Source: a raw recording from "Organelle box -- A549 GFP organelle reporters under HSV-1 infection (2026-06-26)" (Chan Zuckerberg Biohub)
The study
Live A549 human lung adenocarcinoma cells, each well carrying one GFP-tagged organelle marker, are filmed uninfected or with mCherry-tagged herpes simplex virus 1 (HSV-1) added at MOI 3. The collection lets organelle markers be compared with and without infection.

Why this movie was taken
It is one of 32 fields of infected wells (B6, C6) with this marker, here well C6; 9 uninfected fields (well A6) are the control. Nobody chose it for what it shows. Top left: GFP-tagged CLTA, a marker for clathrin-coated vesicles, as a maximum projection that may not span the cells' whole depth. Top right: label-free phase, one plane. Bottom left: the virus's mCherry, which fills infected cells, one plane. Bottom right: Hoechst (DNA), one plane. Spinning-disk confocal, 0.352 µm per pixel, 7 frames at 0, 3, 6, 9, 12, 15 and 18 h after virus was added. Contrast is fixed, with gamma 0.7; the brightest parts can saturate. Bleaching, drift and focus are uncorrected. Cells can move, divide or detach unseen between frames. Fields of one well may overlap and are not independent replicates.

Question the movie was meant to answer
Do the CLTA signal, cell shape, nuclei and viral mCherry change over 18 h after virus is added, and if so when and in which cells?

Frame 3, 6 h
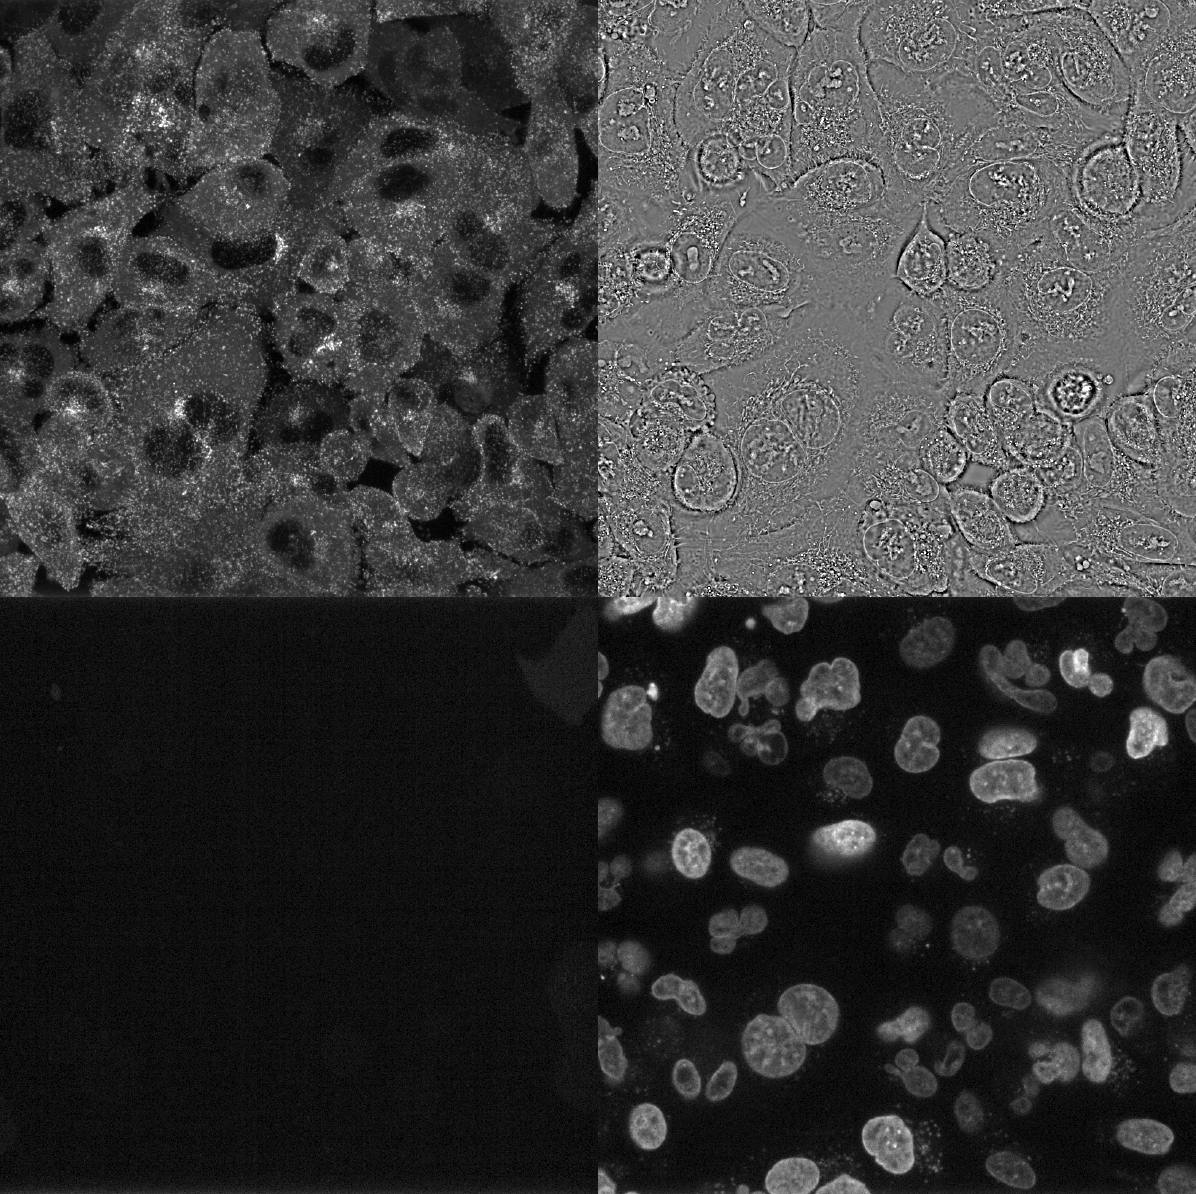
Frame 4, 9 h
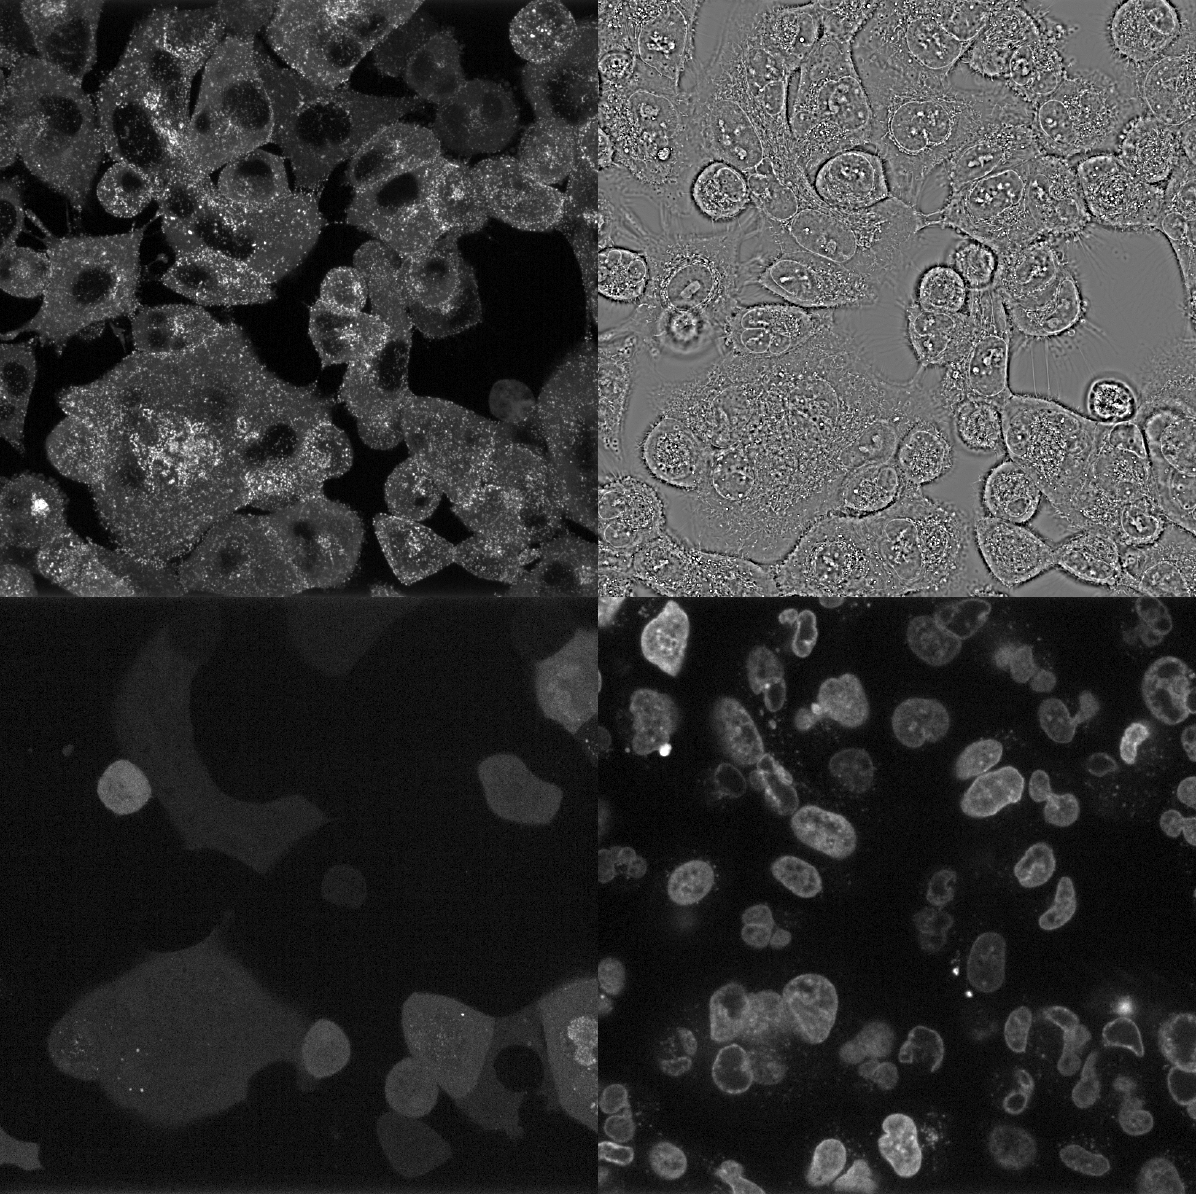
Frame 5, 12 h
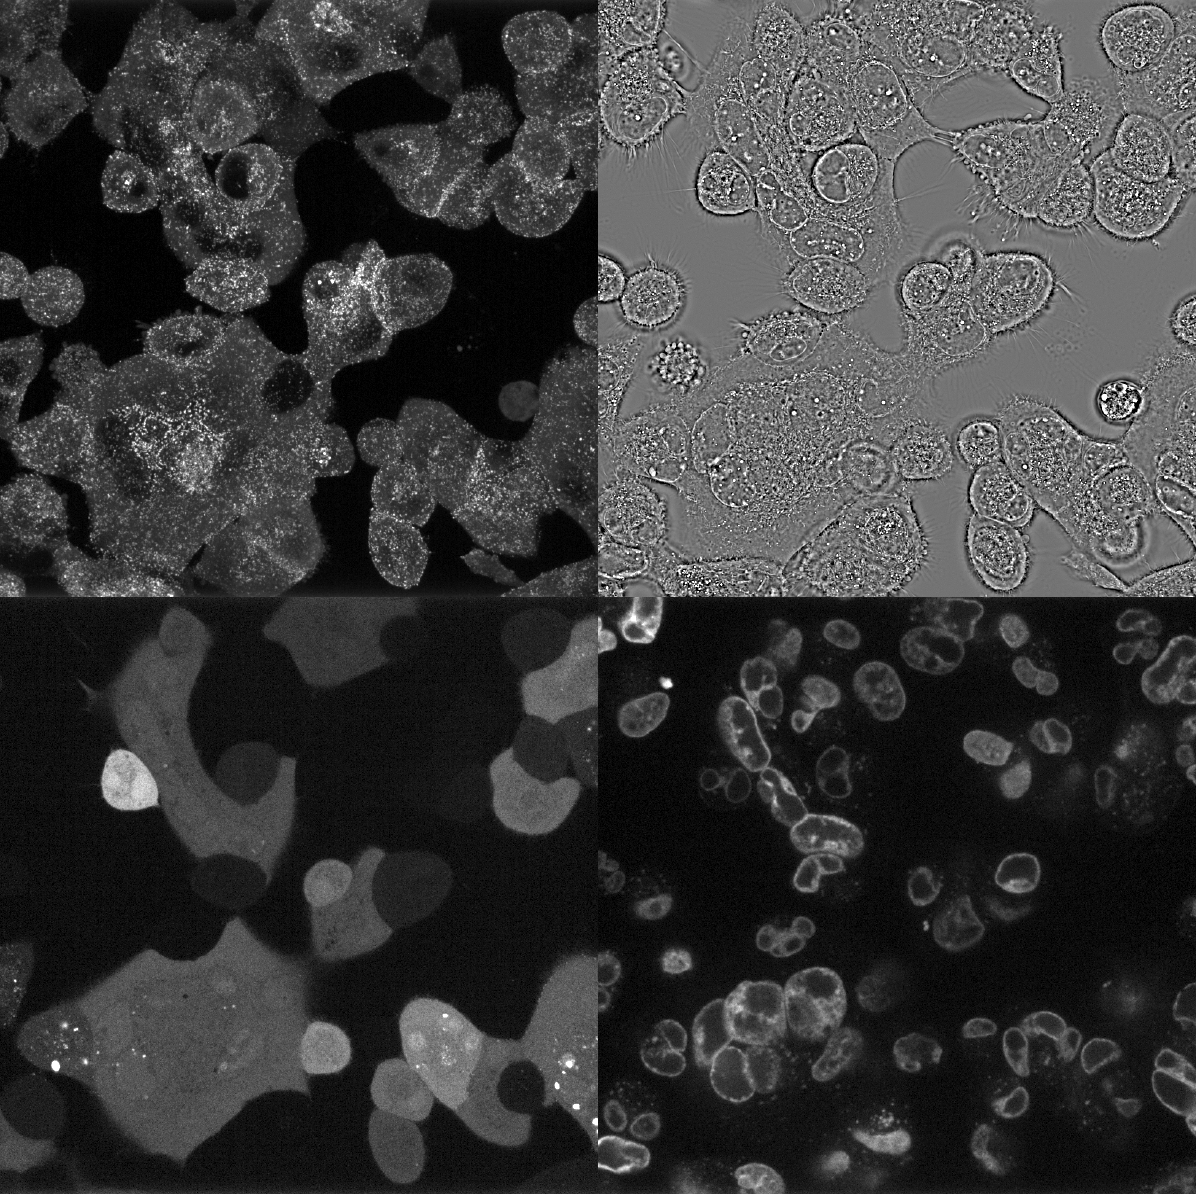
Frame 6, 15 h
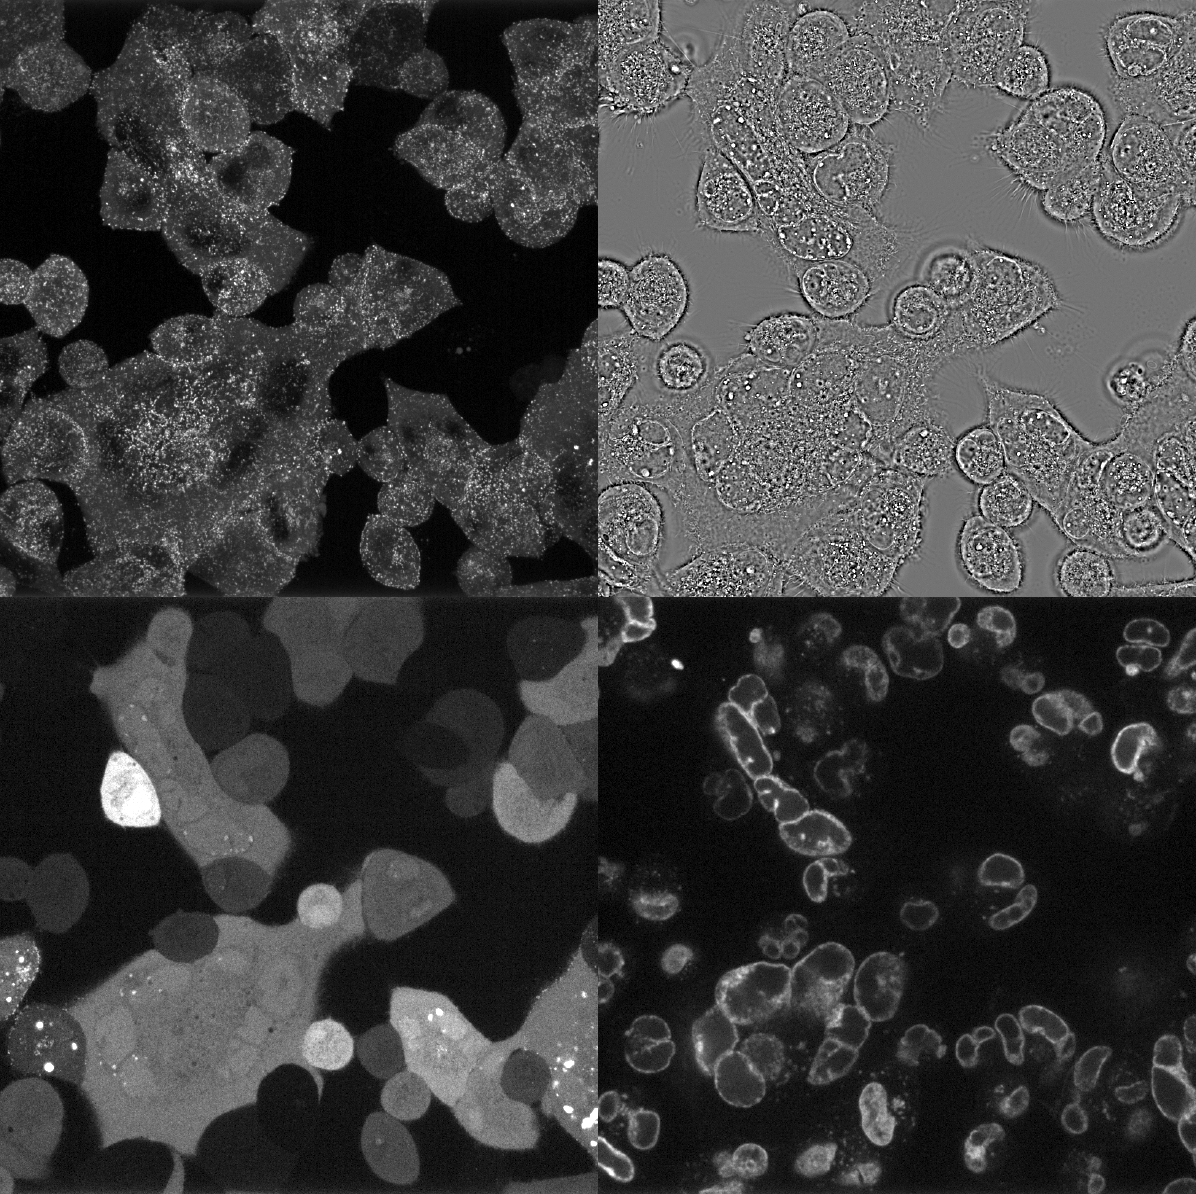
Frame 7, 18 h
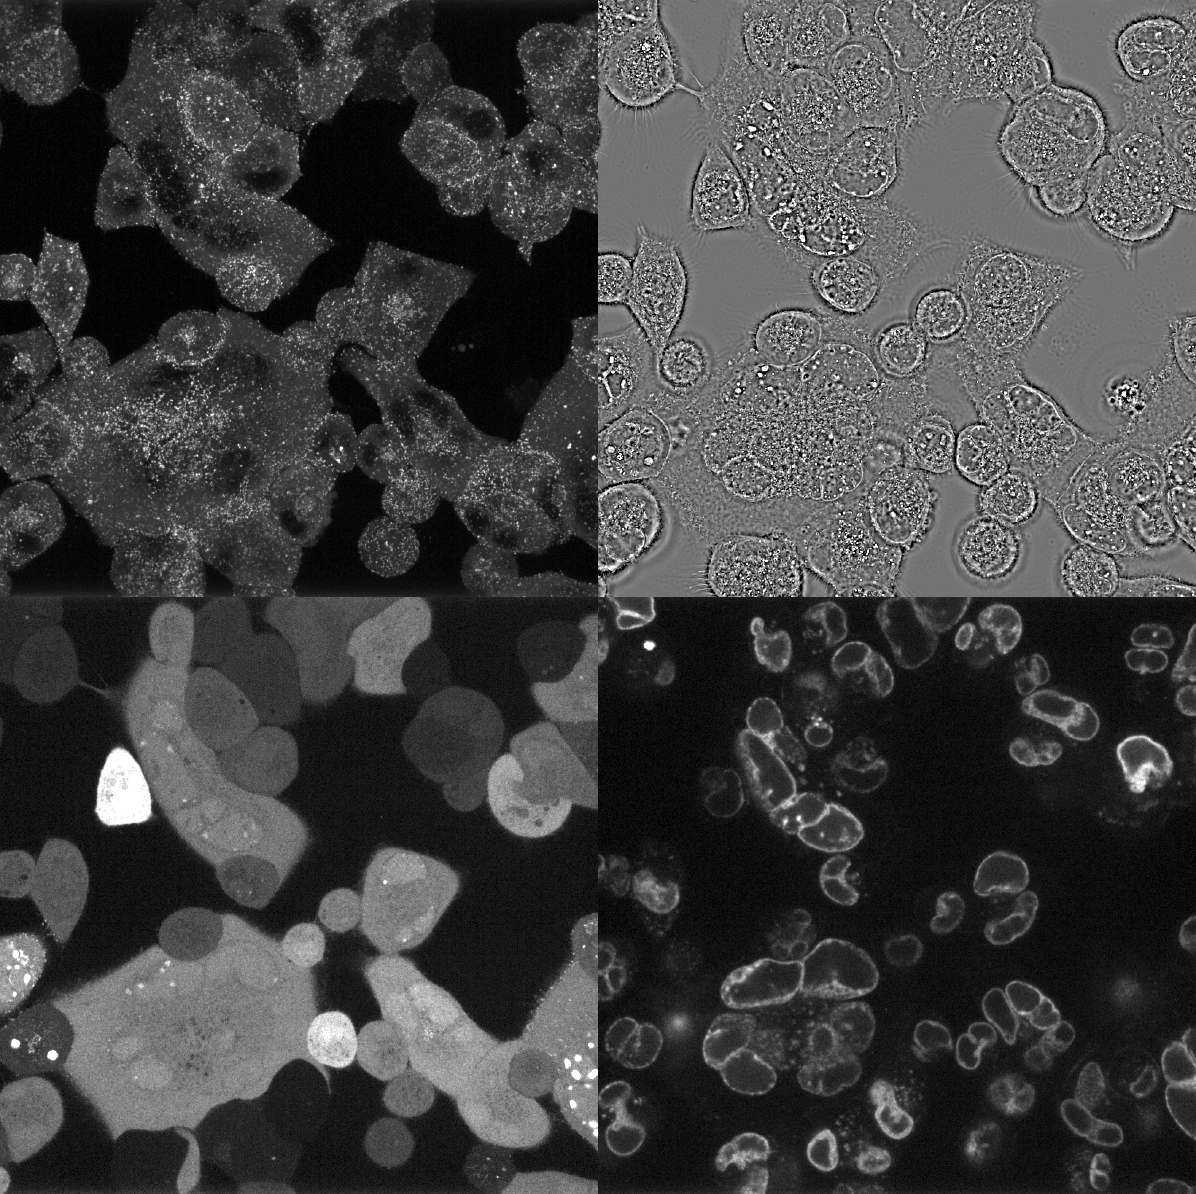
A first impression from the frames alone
Dim cells stay nested in concave pockets of bright infected cells for hours without mixing. Several rounded dim cells sit against bright syncytia and displace the bright cytoplasm along smooth, sharp arcs for 3-6 h. Long contact with strongly expressing fusogenic neighbours would be expected to allow fusion if viral glycoproteins were enough. Their persistence suggests that a target-side factor such as receptor level, rounding, cortical tension or superinfection resistance sets fusion competence. Simple stacking in one optical plane is the main alternative.

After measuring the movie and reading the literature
Round infected cells touch giant cells without merging
In herpesvirus-infected lung cells, 12 of 12 hand-picked cells pressed into large bright neighbours showed no visible merging over 3 to 9 hours, but three of five flat neighbour pairs stayed separate too, so the films do not show that the nested cells have a special block to fusion.

The decisive tests for a nested-cell block cannot be run here: there is no z-stack of the virus channel, membrane dye, or staining for nectin-1, gD or gB, and no blind score of all 32 fields was made. The one available comparison was not significant (0 of 12 nested vs 2 of 5 flat boundaries faded, p = 0.07, chosen after the fact).

What is seen is clear. Late in HSV-1 infection the field becomes a mosaic of large flat multinucleate cells and small rounded ones. At the three named sites the nested cell held 4-13% of the host's linearised mCherry at 12 h and 45-51% at 18 h, with sharp edges. CLTA and phase show a cell in each notch. Across three movies, 12 of 12 hand-picked nested cells stayed distinct, 8 for 6-9 h and 4 for shorter or less certain intervals. Free mCherry should equalise quickly after fusion (inference), so these cells had not joined their hosts. Eight of 12 brightened clearly; four hardly did. Late infection onset would fit, and onset differences over 3 h are published for an mCherry HSV-1, but frames 3 h apart cannot exclude brief transfer. One profile of four rises near the edge, and one nested cell reached 85% of its host.

The nested geometry needs neither a dim cell nor a large host: one brighter disc sits in a dimmer host, and single-cell hosts are notched too.

The interpretation assumes long contact should cause fusion. In HSV-1 infection cell fusion is reported to be rare, and this strain is unnamed. Fusion probably occurs here: the giant went from two nuclei to about five or six between 6 and 9 h, and two flat boundaries in the lower-right complex faded. Yet three of five flat pairs stayed distinct for 3-9 h. The only hint of selectivity is that single complex, where the disc stayed separate as flat neighbours merged. A C_6_10 lobe that matched its giant and later separated shows that brightness convergence can mislead.

Could processing have made this? The mCherry is one unprojected plane, so projection cannot create the notch or step. The single plane can hide host cytoplasm above or below, the CLTA projection can make stacked cells look side by side, and 3 h sampling can hide events. Gamma was undone before measuring.

The nearest opened paper (PMC5962101) already describes rare, partner-dependent HSV fusion; target-side restraint by zyxin is also known. What remains new is a live description, not a mechanism. The observation stands; it is most likely incomplete fusion, rounding and uneven infection.

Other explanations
1. Target-side block (rounding, cortical tension, receptor level), about 15-20% as the main cause. For: the lower-right disc stays at 0.45 with a sharp edge while two flat boundaries of the same complex fade. Against: 3 of 5 flat pairs persist too. Receptor, gD and tension were not measured.
2. gD/nectin-1 exclusion, about 10%. For: published for virus entry. Against a simple form: the three named cells were nearly mCherry-negative at 12 h yet unfused. mCherry is not a gD measure.
3. Stacking in z as the whole account, about 10%. The host is excluded from the notch in the mCherry plane, but a lamella above or below, and real membrane contact, are untested.
4. Fusion without mCherry mixing: very unlikely, given uniform filling and sharp steps.
5. Display or saturation artefact: rejected for the three named sites, which are below saturation.
The percentages overlap, because mechanisms can act together.

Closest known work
Nearest: PMC5962101 (opened in passages). Same: states that cell fusion rarely occurs in HSV-1 infections, and that gB syncytial mutants prefer uninfected partners while gK mutants prefer infected ones, so fusion is incomplete and partner-dependent. Differs: fusion ratios and drug tests, no live nested cells in the passages read. Left as new: only a live description of rounded cells lodged unmixed beside large A549 hosts.
PMC12724350 (opened in passages): removing zyxin from target cells raises HSV-1 glycoprotein fusion, and RPE-RPE fusion was not detected. Differs: transfected cells, no rounding.
PMC10950026 (opened in passages): gD removes nectin-1 and blocks later virus infection. Differs: virion entry, not cell fusion.
PMC4810564 (opened in passages): gD-independent superinfection exclusion. Differs in the same way.
PMC5671993 (opened in passages): mCherry HSV-1 onset varies by more than 3 h at MOI 5. Relevant to the dim/bright mosaic; fusion not addressed in the passages read.
PMC7423972, PMC4148660 (not opened; abstracts): mitotic rounding raises surface tension and pushes on surroundings. Lead only.

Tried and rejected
Stacking as a full explanation: not supported in the mCherry plane, but not excluded over the whole depth. Dimness as a requirement: rejected, since one brighter disc also sits unmixed in a dimmer host. Slow leak: no clear internal gradient in 3 of 4 profiles; the fourth rises near the edge, as optical blur or an oblique edge could also cause. Contact-arc lengths: discarded, since rays can hit other cells and radius scatter is large. Equal brightness as proof of fusion: rejected after the C_6_10 lobe. Searches for rounded cells refractory to viral fusion and for infected versus uninfected targets found no direct precedent. A first plotting script failed and was rerun.

